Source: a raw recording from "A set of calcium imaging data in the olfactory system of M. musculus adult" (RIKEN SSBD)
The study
Two-photon GCaMP imaging in living adult mice of olfactory sensory neurons and of mitral/tufted (M/T) cell dendrites in olfactory bulb glomeruli, under controlled nasal airflow and odor presentation. Across the collection, airflow rate, odor, odor dilution, and periodic versus continuous airflow are varied.

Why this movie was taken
It is one trial (field posterior4, trial 1) of a nasal airflow series, at rate 100 (probably mL/min); the caption names no odor. It shows M/T dendrites in glomeruli; GCaMP variant and mouse line are not given. Both panels show the same 509 x 509 µm field, 1.99 µm per pixel. Left: gray fluorescence, fixed contrast, lightly smoothed. Right: dF/F against the mean of 0-9 s, blurred by 4 µm: black no change, red +30%, yellow +80%, white +150% or more, blue -25%, cyan -50%. There are 104 frames, 0.429 s apart (3-frame running mean), from 0.0 to 44.2 s of a 45 s recording. Stimulus times were not recorded; onset at about 13 s is inferred from other sampled trials, and the end is unknown. Motion and bleaching are uncorrected. Sniffs are not resolved, and fast flicker or banding may be aliasing.

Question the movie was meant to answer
Does M/T dendrite calcium change in this field during the nasal airflow trial, and if so, where, when and in which direction?

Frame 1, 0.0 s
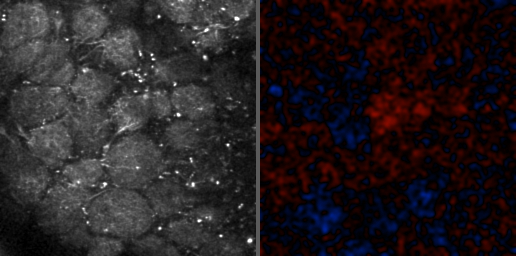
The field is a sheet of glomeruli in the olfactory bulb, where mitral/tufted (M/T) cells spread their dendritic tufts to receive input from the nose. The tufts fill rounded, GCaMP-lit domains roughly 60-140 µm across, and the dim rims between them are probably unlabelled juxtaglomerular cells and glia. Fibre bundles converging on several domains are probably primary dendrites entering their tufts. The scattered bright specks may be dendrites cut in cross-section or autofluorescent debris.

From other work, sensory neurons sharing one receptor converge on one glomerulus and release glutamate. This depolarises the tufts and admits calcium through NMDA receptors and voltage-gated channels, while local GABAergic cells restrain them. Sensory neurons can also respond to the mechanical force of air, so airflow without an added odor could excite some glomeruli and, through inhibition, silence others.

The tufts are now at pre-stimulus rest, but not uniformly. A cluster of small central glomeruli sits modestly above its own baseline mean, while a neighbouring glomerulus and several farther below sit slightly under theirs. Because these patches match glomerular size, they probably reflect ongoing, perhaps breathing-linked, activity shared within each tuft, though slow sampling of sniff rhythms could produce similar flicker. Nothing here yet indicates a response.

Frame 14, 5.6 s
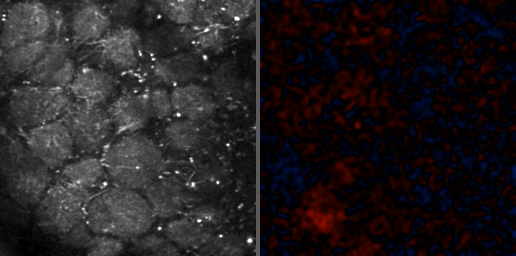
The M/T tufts are still in spontaneous activity, and individual glomeruli drift up and down on their own schedules. The central cluster that began above its mean fell to about baseline by 1.7 s and dipped slightly below it near 3.9 s. The glomerulus left of the large lower oval one stayed about 7-8% low until 3.0 s, crossed its mean near 4 s and was about 7% raised at 5.6 s, with its small upper neighbour weakly following. The tufts right of the oval ran the other way, rising from about -6% to +8% at 3.0-4.3 s and falling back below their mean by 5.6 s.

Because these swings last seconds and fill single glomeruli or parts of them, they probably reflect receptor-neuron input and local inhibition shared by neighbouring tufts, rather than pixel noise. Aliased sniffing remains possible. The wider, shallow dip across much of the field from 0.9 to 2.6 s could be a common change in breathing or brain state, or a small focus shift.

All these changes precede the inferred airflow onset and lie within the baseline window, so they set the size of fluctuation a real response must exceed.

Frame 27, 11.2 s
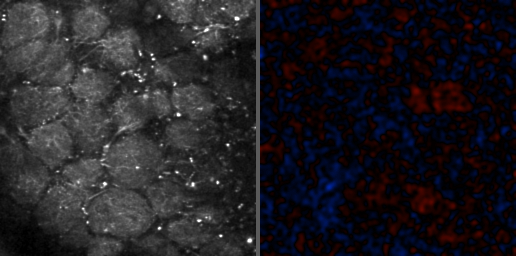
The M/T tufts are still running on spontaneous drive, with each glomerulus rising and falling separately before the inferred airflow onset. The two glomeruli flanking the large lower oval one moved in opposite directions. The left one, raised at 5.6 s, declined slowly, reached baseline only near 9.2 s and sat about 5% below it from 10.3 s, while the right one dipped to about -7% near 7.3 s and was as far above its mean by 11.2 s. At 8.6 s the lower glomerulus of a left-central pair rose to about +11% while its lower-left neighbour fell by about 7%, and both had largely faded by 10.3 s.

Such opposed swings argue against a purely field-wide cause. They could reflect separate receptor inputs, or inhibition between glomeruli through juxtaglomerular circuits, but co-occurrence cannot show which. A weak, broader rise over the left and upper field from 6.4 to 8.6 s may be a shared breathing, state or focus change.

The adjacent pair right of centre stayed raised from 8.6 to 11.2 s, so even a lift lasting seconds need not be an airflow response.

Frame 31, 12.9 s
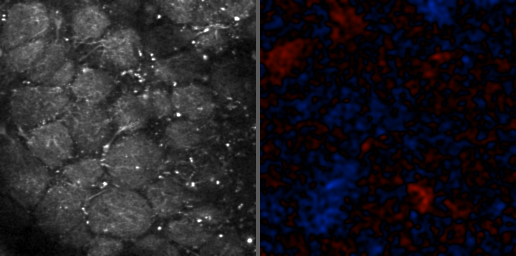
The M/T tufts are reshuffling their ongoing activity just before the inferred airflow onset, with different glomeruli taking over. The raised pair right of centre relaxed to about baseline by 12.4-12.9 s. Two upper-left glomeruli, one at the top and one beside the left edge, began rising near 12.0 s and were clearly raised by 12.9 s, while one at the upper right sank from 12.4 s.

Around the large lower oval glomerulus, the earlier opposition deepened. The tufts on its left, with their small upper neighbour, sank further, and those on its right rose until about 12.0 s, then held. That rise has narrowed to part of the glomerulus, so a subset of tufts may be active, though slight tissue movement could also restrict it.

Separate receptor-neuron drive plus local inhibition probably explains this mixture. The new rises stay modest and start about a second before the inferred onset, more than the running mean alone should smear. They may be spontaneous, or airflow may have begun earlier than inferred.

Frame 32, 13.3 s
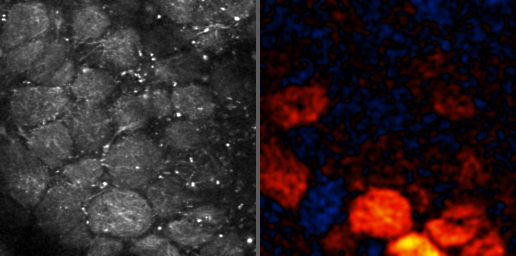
Airflow has probably now reached the nose, because M/T tufts in a subset of glomeruli load with calcium together, far beyond the earlier drift. In one 0.43 s step the large lower oval glomerulus goes from near baseline to roughly +30-50%, and the one at the bottom edge reaches about +80%. Their lower-right neighbours, one at the lower left edge, one mid-left and, weakly, one right of centre also rise. The running mean blurs the onset and probably understates its steepness.

Each strong rise stops at a glomerular border, as expected if receptor neurons of particular types release glutamate onto all tufts there. Mechanical sensitivity could explain this, but trace odor in the air could too.

The glomerulus left of the oval stays below baseline. Its dip came first, so it is not yet evidence of airflow-evoked inhibition. The two upper-left glomeruli raised at 12.9 s have faded, so their rises were probably spontaneous rather than early airflow responses.

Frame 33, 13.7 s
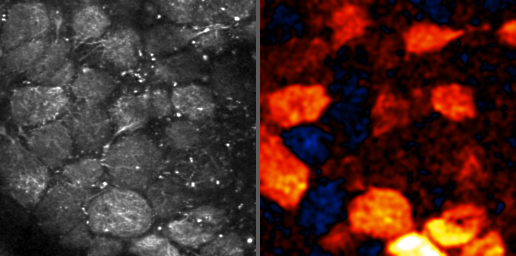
The M/T response is strengthening in the first responders and appearing in more glomeruli, while a few others lose calcium. The bottom-edge glomerulus climbs to about +150%, and its lower-right neighbours, the mid-left and the lower-left-edge glomeruli also strengthen. New rises of about 30-40% appear in a top-left glomerulus, an upper-right one and one at the right edge. Their lag need not mean slower receptor input: the first response grades along the image rows even within single glomeruli, as if airflow arrived partway through a scan that had already passed the upper ones. The central glomerulus is a likelier case of real delay, because it lags the mid-left one on the same rows.

In the upper-right glomerulus the signal tapers along the fibre bundle, and in the central one it follows the converging fibres. Calcium is therefore probably entering primary dendrites as well as tufts, perhaps carried by back-propagating spikes.

The glomerulus wedged between the two active left-hand ones now drops clearly below baseline, having been near it at 13.3 s. This is better evidence for evoked inhibition than the older dip left of the oval. Periglomerular and short-axon cells could mediate it, but loss of excitatory drive would look the same.

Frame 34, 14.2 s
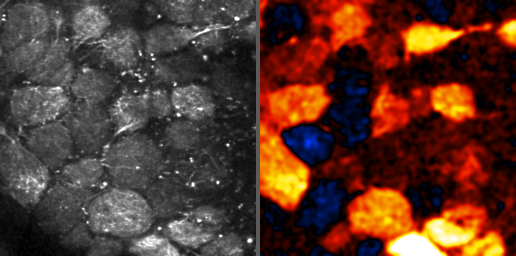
The M/T response is still building in most glomeruli, and those that appeared after the oval are overtaking it. The upper-right glomerulus roughly doubles its rise to about +85%, and its neighbour at the right edge climbs with it, while the large oval gains only from about +50 to +60%. Allowing for the running mean, the oval's calcium probably peaked in its first responding scan and is already falling beneath the smoothed trace. Its drive was therefore brief, or feedback inhibition of tufts or of receptor-neuron terminals cut it short, whereas input to the upper-right tufts is still accumulating. Which of them truly began first remains uncertain, because the scan reached them at different moments.

Calcium now stands out farther along the upper-right fibre bundle, supporting entry into primary dendrites.

The wedged left-hand glomerulus sinks further, approaching -25% at its centre. Scattered light from its bright neighbours would raise its signal, so the drop is probably real suppression, though its cause remains open. The pair just to its right dips only slightly. The tufts left of the oval barely change, so that older dip still shows no clear airflow effect.

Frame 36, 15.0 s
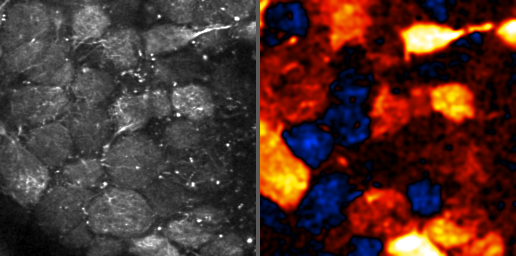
The M/T response is splitting into transient and building glomeruli, while suppression appears in new places. The large oval falls from about +60% to +25% within 0.8 s, the mid-left glomerulus falls from about +45% to +20%, and the oval's lower-right neighbours also decline. Meanwhile the upper-right glomerulus climbs from about +85% to +130%, the right-edge one strengthens similarly, and the lower-left-edge and right-of-centre glomeruli hold near +70% after a slight peak at 14.6 s.

Because some tufts gain calcium as others lose it, a simple end of airflow does not explain the decline. Brief receptor input, receptor adaptation or feedback inhibition probably does; the oval's fall fits the earlier idea of limited gain.

Tufts on the oval's right, raised before onset, now form a distinct patch about 10% below baseline. The tufts left of the oval sink a little further, so airflow may affect them after all, while the pair beside the wedged glomerulus has scarcely moved. The wedged glomerulus holds near -25% at its centre. The delayed dip on the oval's right fits recruited lateral inhibition, but withdrawal of spontaneous drive remains possible.

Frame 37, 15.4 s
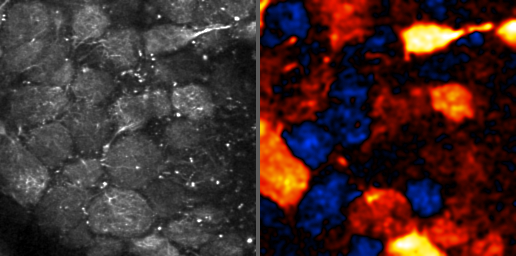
Most activated M/T tufts are now losing calcium, so the decline has spread from the early responders to glomeruli that were still holding. The right-of-centre glomerulus falls from roughly +65% to +45%, the bottom-edge one comes off its peak, and the top-left, central and lower-left-edge ones also weaken. The mid-left rise becomes patchy. The oval, which dropped first, now roughly levels off, while the upper-right glomerulus and its fibre bundle stay strongly raised.

This staggered decline probably reflects receptor adaptation or feedback inhibition acting at different rates, with GCaMP's slow decay lagging behind. A shared fall in drive, such as a breathing change, could add to it, with the upper-right tufts clearing calcium more slowly.

The wedged glomerulus and the tufts beside the oval stay suppressed without clearly deepening. Suppression does extend upward from the adjoining pair, into part of the glomerulus beside the top-left responder. Lateral inhibition could be broadening, but fading excitation there may simply unmask it.

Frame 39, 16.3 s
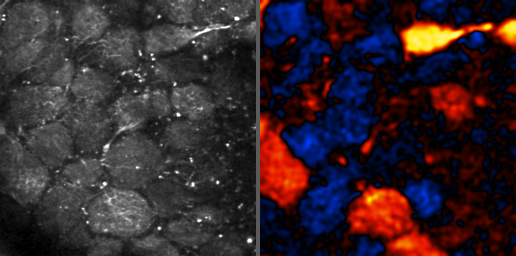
The M/T tufts of the large oval glomerulus are regaining calcium while most other responders keep losing it. The oval climbs steadily from about +25% to +35% through most of its area, so calling it simply transient at 15.0 s was premature. Renewed receptor input, perhaps with a breath, or release from inhibition could drive this second rise. Its suppressed neighbours on both sides stay low, which argues against a field-wide cause.

The bottom-edge glomerulus falls from above +100% to roughly +35-45%, and its lower-right neighbours approach baseline. The right-of-centre and lower-left-edge ones also decline, while the upper-right one remains strongest despite easing to about +95%.

Shallow dips now spread through the upper-left glomeruli and the one between the top-left and upper-right responders. Two of these had briefly risen by about 20% at onset, so lost drive could explain their change as well as broader inhibition. The large glomerulus above the oval has merely returned to baseline. The central tufts sit near baseline while their fibre bundle brightens locally, possibly dendritic calcium, though a slight focus shift is equally plausible.

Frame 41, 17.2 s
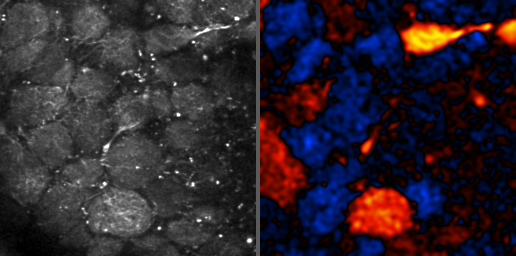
The M/T population is narrowing to a few sustained glomeruli, and a second early responder begins to regain calcium. The mid-left glomerulus, patchy at 16.3 s, rises only from about +5% to +10% by 17.2 s, while the oval has peaked near +40% at 16.7 s and holds just below that. Both responded early and faded first, so they could share renewed receptor input or release from feedback inhibition, but the mid-left rise is no larger than baseline drift.

The bottom-edge and right-of-centre tufts drop to within 10% of baseline, mostly by 16.7 s, while the lower-left-edge ones decline more gently and the upper-right ones stay strongest, near +70%. GCaMP decay alone should not differ this much, so the upper-right tufts are probably still being driven.

The wedged glomerulus and the oval's left neighbour stay suppressed, and an upper-left dip deepens to about -15%, so inhibition or lost drive persists. The central fibre spot reaches about +45% while its tufts sit near baseline. The field has slid sideways by far too little to produce this, so calcium confined to that dendritic segment, or a small local focus change, remains the likelier explanation.

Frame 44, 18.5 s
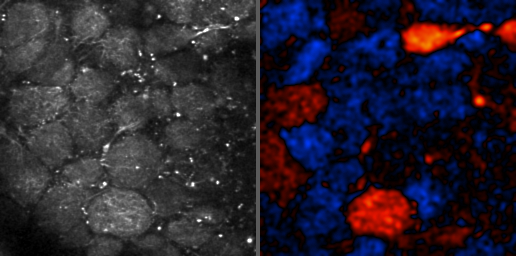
The M/T response is running down in all the main remaining glomeruli, including the large oval. The oval's tufts slip from about +37% to +25% by 18.0 s and then level off, losing about a third of their rise, as do the upper-right ones, which fall from about +70% to +45% with their fibre bundle and the right-edge glomerulus. The lower-left-edge tufts halve to below +10%. The mid-left glomerulus gains slightly to about +12% while the oval falls, so the two are no longer moving together and probably do not share one slow drive. The upper-right decline is still much slower than the bottom-edge fall seen earlier, suggesting waning drive as well as slow GCaMP decay.

Below-baseline calcium now spreads through the central and right-of-centre glomeruli by 18.0 s, including tufts that had been excited. Post-excitatory inhibition or lost spontaneous input could cause this undershoot, but so could a shared breathing change, a focus shift or bleaching, because it is shallow and broad. The wedged glomerulus remains more clearly suppressed, whereas the oval's left neighbour eases by only a few percent, so inhibition is probably not changing uniformly.

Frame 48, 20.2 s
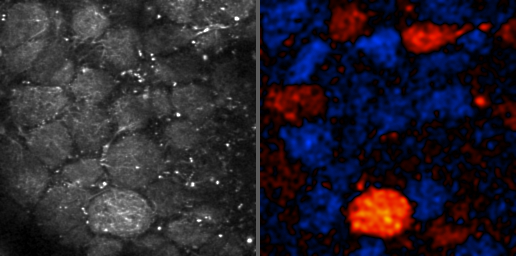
The M/T tufts of the large oval glomerulus are gaining calcium again, so they are being actively driven rather than slowly clearing an early load. The oval climbs from about +25% to a peak near +47% at 19.7 s and has just begun to ease by 20.2 s. That is a third rise, after peaks at 14.2 and 16.7 s, and it stays below the first one near +60%. Breathing sampled too slowly could produce such regular returns, as could slowly varying receptor input or feedback inhibition. The top-left glomerulus also rises modestly, to about +14%, while the oval's lower-right neighbours stay only weakly raised.

The upper-right tufts meanwhile fall to roughly +25%, the right-edge ones to about +10%, and the lower-left-edge ones near baseline. Opposite trends argue against a field-wide cause and suggest receptor-specific drive or adaptation.

The wedged glomerulus stays suppressed, and the glomerulus between the top-left and upper-right responders becomes a more distinct dip, near -16%. The central undershoot persists. Both flanks of the oval remain low; the right one eases slightly, while the left one's recovery has not continued. Lateral inhibition could be holding them down, but lost drive remains possible.

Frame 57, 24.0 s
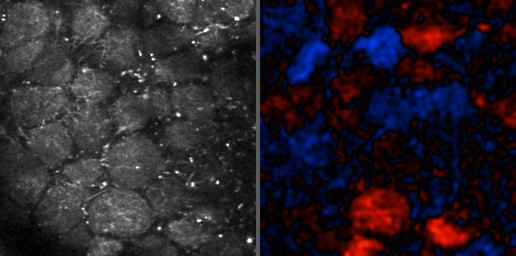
The M/T population changes over at the end of this interval, perhaps because airflow stops. The large oval's tufts dip to about +30% at 21.0-21.5 s, rise once more to about +53% at 22.7 s, then fall steadily to below +20% by 24.0 s. Their peaks have come about every 3 s since 16.7 s and shift progressively along the image rows even within the oval, so they are probably breaths sampled too slowly rather than a true 3-s rhythm. Tufts are known to follow breathing, which mice run at 2-12 Hz (PMC7378796). The mid-left tufts rise to about +19% at 21.5 s, during the oval's dip, but scan timing could account for some of that opposition.

A bottom-edge glomerulus just left of the onset responder, below baseline since 14 s, begins recovering near 22 s and jumps to about +28% by 24.0 s. The oval's lower-right neighbours, which did respond at onset, rise similarly, and tufts just below the upper-right glomerulus start to. A response to the change of flow, a large breath or rebound from inhibition would all fit.

Suppression lifts from both flanks of the oval and eases in the wedged glomerulus, as expected if lateral inhibition relaxes or spontaneous drive returns. Two upper glomeruli stay near -15 to -20%, however, and the central band remains low, so recovery is local rather than a field-wide reset.

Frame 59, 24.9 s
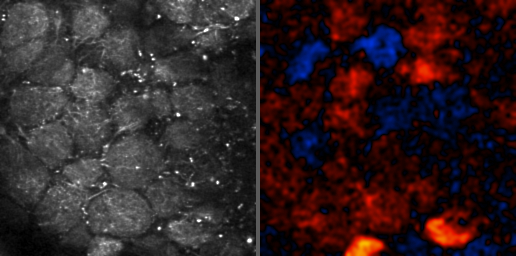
The M/T population continues to hand activity from the sustained glomeruli to a different set, which makes the change at 24.0 s more than a one-frame fluctuation. The left bottom-edge tufts climb to about +55-60% and the crescent of tufts at the oval's lower right to about +40%, while the oval eases further, to roughly +15%, and the upper-right tufts to about +16%. The end or a change of airflow, sensed by flow-sensitive receptor neurons, could explain both directions; a strong breath or rebound from inhibition remains possible.

New responders also emerge. A glomerulus just below the upper-right one builds to about +35%, and the pair beside the wedged glomerulus reaches roughly +15-20%. These, like the left bottom-edge tufts, had been below baseline during the first response, so this is not a replay of the onset pattern but nearly its complement. Relief from inhibition fits that well, though separate airflow-off input would too.

Suppression keeps lifting: the oval's flanks now sit above baseline, the wedged glomerulus's dip shrinks slightly and the central band becomes shallower. The two upper glomeruli also ease, from about -15% to -11%, but remain the lowest in the field. The weak, widespread rise of a few percent could include a breathing or focus change.

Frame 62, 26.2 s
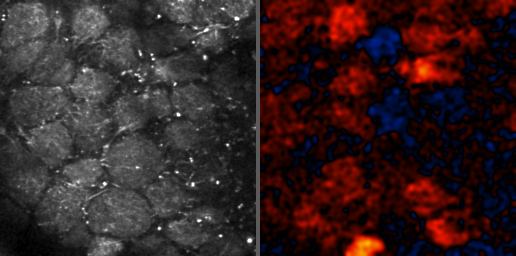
The M/T population is now releasing most of its remaining suppression as the large oval's tufts finish clearing their calcium, falling from about +14% to +5%. The wedged glomerulus reaches baseline by 26.2 s, and the upper-left one does the same from about -12%. Of the two persistently low upper glomeruli, only the one between the top-left and upper-right responders stays suppressed, near -8%, and the central glomerulus remains about 5% low.

The oval's right neighbour keeps climbing, from about +7% to +16%, and the small glomerulus at its upper left reaches about +13%. Their earlier dips and this overshoot as the oval quiets fit relief from lateral inhibition with rebound, but returning or new receptor input could do the same.

The second wave is also splitting: the lower-right tufts drop from about +40% to +22%, while the left bottom-edge ones hold near +55%, those below the upper-right glomerulus peak near +45% and the top-left ones reach about +25%. These unequal time courses argue against one shared breath, though flow-off responses with different adaptation remain a guess.

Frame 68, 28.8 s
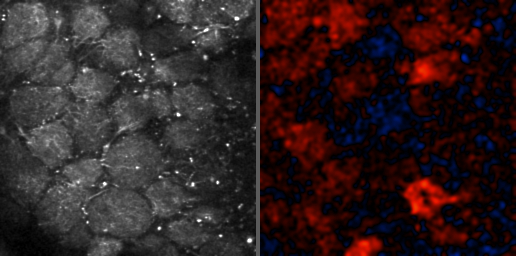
The M/T tufts to the right of the large oval are still gaining calcium as most of the second wave runs down. They climb gradually from about +16% to +24%, although the oval was already near baseline at the start. The small glomerulus at its upper left fades instead. This weakens my suggestion that brief rebound from the oval's inhibition explains both rises; sustained receptor input or slow spontaneous drive now seems likelier on the right. The rise forms a ring around a core that drops back to about +5%. The core is as bright as the rim at rest and swung by 10% or more on its own before airflow, so it is probably a separately driven group of tufts rather than a vessel or unlabelled tissue.

The left bottom-edge tufts fall from about +55% to +28% and the lower-right ones fade, consistent with waning drive plus GCaMP decay, while those below the upper-right glomerulus decline more slowly. The wedged glomerulus, suppressed from onset until 25.7 s, now overshoots to about +12%. Rebound could explain this, but it is close in size to baseline drift. The central dip nearly disappears, then returns weakly by 28.8 s, so it probably includes fluctuating spontaneous activity rather than only lingering evoked inhibition.

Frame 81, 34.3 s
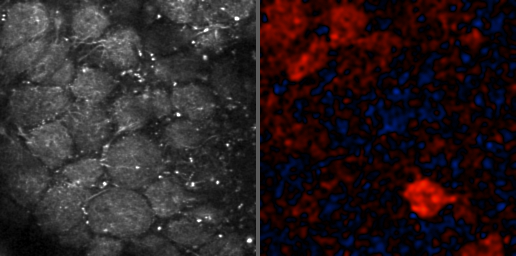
The M/T population is returning to glomerulus-by-glomerulus drift as the second wave ends, except for sustained activity to the right of the large oval. The left bottom-edge tufts come within 5% of baseline by about 30.5 s and those below the upper-right glomerulus reach it by about 33 s, consistent with fading drive plus GCaMP clearance.

The tufts right of the oval instead hold at about +20-25%, so receptor input or persistent local excitability probably still drives them. Their dim core starts to fill by 34.3 s, reaching about +17%. The core tufts have swung independently of the rim before and the tissue has not slid sideways here, so they have probably joined in, though a small focus shift could also fill the core.

The long-suppressed upper glomerulus, still slightly low at 33.5 s, rises to about +8% by 34.3 s, as the upper-left tufts strengthen again. The formerly suppressed wedged glomerulus falls to about +3% near 30 s, returns to +11% by 33 s and fades again. The central dip nearly vanishes and returns once more. Such modest, reversible swings resemble pre-airflow activity more than a new stimulus response.

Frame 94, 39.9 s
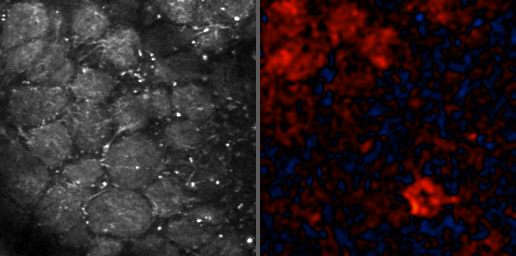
The M/T population is back to slow, glomerulus-by-glomerulus drift, with sustained calcium mainly right of the large oval. The wedged glomerulus, suppressed during the first response, rises again to about +14% near 37.3 s and is back at baseline by 39.9 s, and the smaller of the right-of-centre pair lifts by about 10% between 36.0 and 38.6 s. These swings take seconds and are out of step with each other, as in the baseline period, so they probably reflect local receptor input and inhibition rather than a new stimulus.

The long-suppressed upper glomerulus peaks near +11% at 35 s, returns close to baseline, then reaches about +12% again by 39.9 s, while the upper-left rise broadens and strengthens to as much as +20%. Its earlier low calcium was therefore reversible, not bleaching, although shared breathing or a small focus shift could contribute to this regional rise.

The tufts right of the oval hold near +20-25% at their rim, but their core reaches about +30% at 35.6 s, dims from 38.2 s and is nearly empty by 39.1 s. The core tufts therefore joined for only about 4 s. They probably fluctuate separately from the rim, as they did before airflow; the tissue barely slides over this time, although a focus change cannot be excluded.

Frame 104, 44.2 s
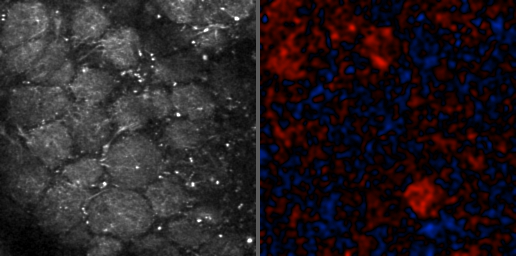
The M/T population ends the recording still drifting glomerulus by glomerulus, with no new coordinated response. Tufts in one small glomerulus of the right-of-centre pair rise to about +19% by 42.5 s and relax by 43.3 s. Those at the large oval's upper left rise more weakly, to about +12% at 41.6 s, and are gone by 42.9 s. Brief receptor input or spontaneous bursts could drive both.

The long-suppressed upper glomerulus, raised to about +19% until 42.1 s, falls to +10% by 42.9 s, and the upper-left tufts weaken too, as shallow dips spread down the left side. This shared shift suggests a breathing or state change, or slight focus movement.

The tufts right of the oval ease to about +15%, perhaps still driven, while their core fills again to the same level by 44.2 s. With sideways movement negligible, separate tuft activity is the likelier reason for the repeated emptying and filling, though focus remains untested.

The clearest airflow-related evidence therefore remains the excitation and suppression from 13.3 s; the wave at 24.0 s may mark airflow's end, but this late drift cannot confirm it.

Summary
Receptor neurons sharing one receptor drive all M/T tufts in one glomerulus, while local GABAergic cells restrain them, so most calcium changes fill whole glomeruli. Until about 12.9 s, glomeruli drifted separately by up to about 10%. At 13.3-13.7 s several rose sharply together, the strongest near +150%, while the wedged left-hand glomerulus dipped. The responses then diverged. Several faded within 2-3 s, and the upper-right tufts peaked near 15 s and declined slowly. The large oval fell from about +60% to +25%, then waxed and waned between about +25% and +53%, with peaks at 16.7, 19.7 and 22.7 s. From about 23 s it ran down as another set rose, and most suppression lifted by 26 s. The tufts right of the oval then held at about +20-25% and were still about 15% raised at 44.2 s amid renewed drift.

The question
The movie answers this partly. M/T calcium clearly changes in both directions. At 13.3-13.7 s it rises in the oval, bottom-edge, lower-right, left-side, right-of-centre and upper glomeruli, far beyond the baseline drift, and falls in the wedged left-hand glomerulus. By 15.0-17.2 s the suppression is broader, while the oval and upper-right tufts stay active. At 24.0-24.9 s a second set rises as the oval falls, about 10 s after the first. The upper glomeruli appear later at onset, but airflow probably arrived partway through a scan, so that order does not show slower input.

The link to airflow is only inferred. In other work, unodorized airflow drove receptor input to about half of glomeruli (reviewed in PMC13116878), so a mechanical response is plausible. Here, stimulus times, breathing and a no-flow trial are missing, and trace odor is not excluded. The dip left of the oval began before onset. Sideways drift stays below about 0.6 µm, but shallow, broad dips could include focus change.

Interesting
1. The second wave is nearly the complement of the first. The left bottom-edge glomerulus, the one below the upper-right responder, the pair beside the wedged one and both flanks of the oval had all been below baseline at 16-20 s. The wedged glomerulus itself later overshoots to about +13%. Of the onset responders, only the oval's lower-right neighbour clearly rises again at the start of this wave. This could be rebound from inhibition or airflow-off input. I am fairly sure of the pattern and unsure of the cause. Repeat with logged flow of different durations, image receptor terminals, and block GABA receptors locally.

2. The oval's repeated returns about 3 s apart are probably breath-by-breath activity sampled too slowly, because their timing shifts along the image rows even within the oval. Mice breathe at 2-12 Hz, and tufts follow that rhythm (PMC7378796). If so, the oval stayed coupled to breathing during the presumed airflow while other early responders ran down. I am confident of the returns, less so of their origin. Record sniffing and image faster, over repeated trials.

3. The tufts right of the oval are suppressed at 17.2 s, then stay raised from about 26 s to the end, with a core that switches on and off separately from the rim. The core did so before onset too, which favours spontaneous tuft activity over tissue movement. The lasting rise could be a circuit after-effect or a spontaneous state. I am moderately sure it is real, but its link to airflow is weak. Compare longer, motion-corrected recordings with and without airflow.

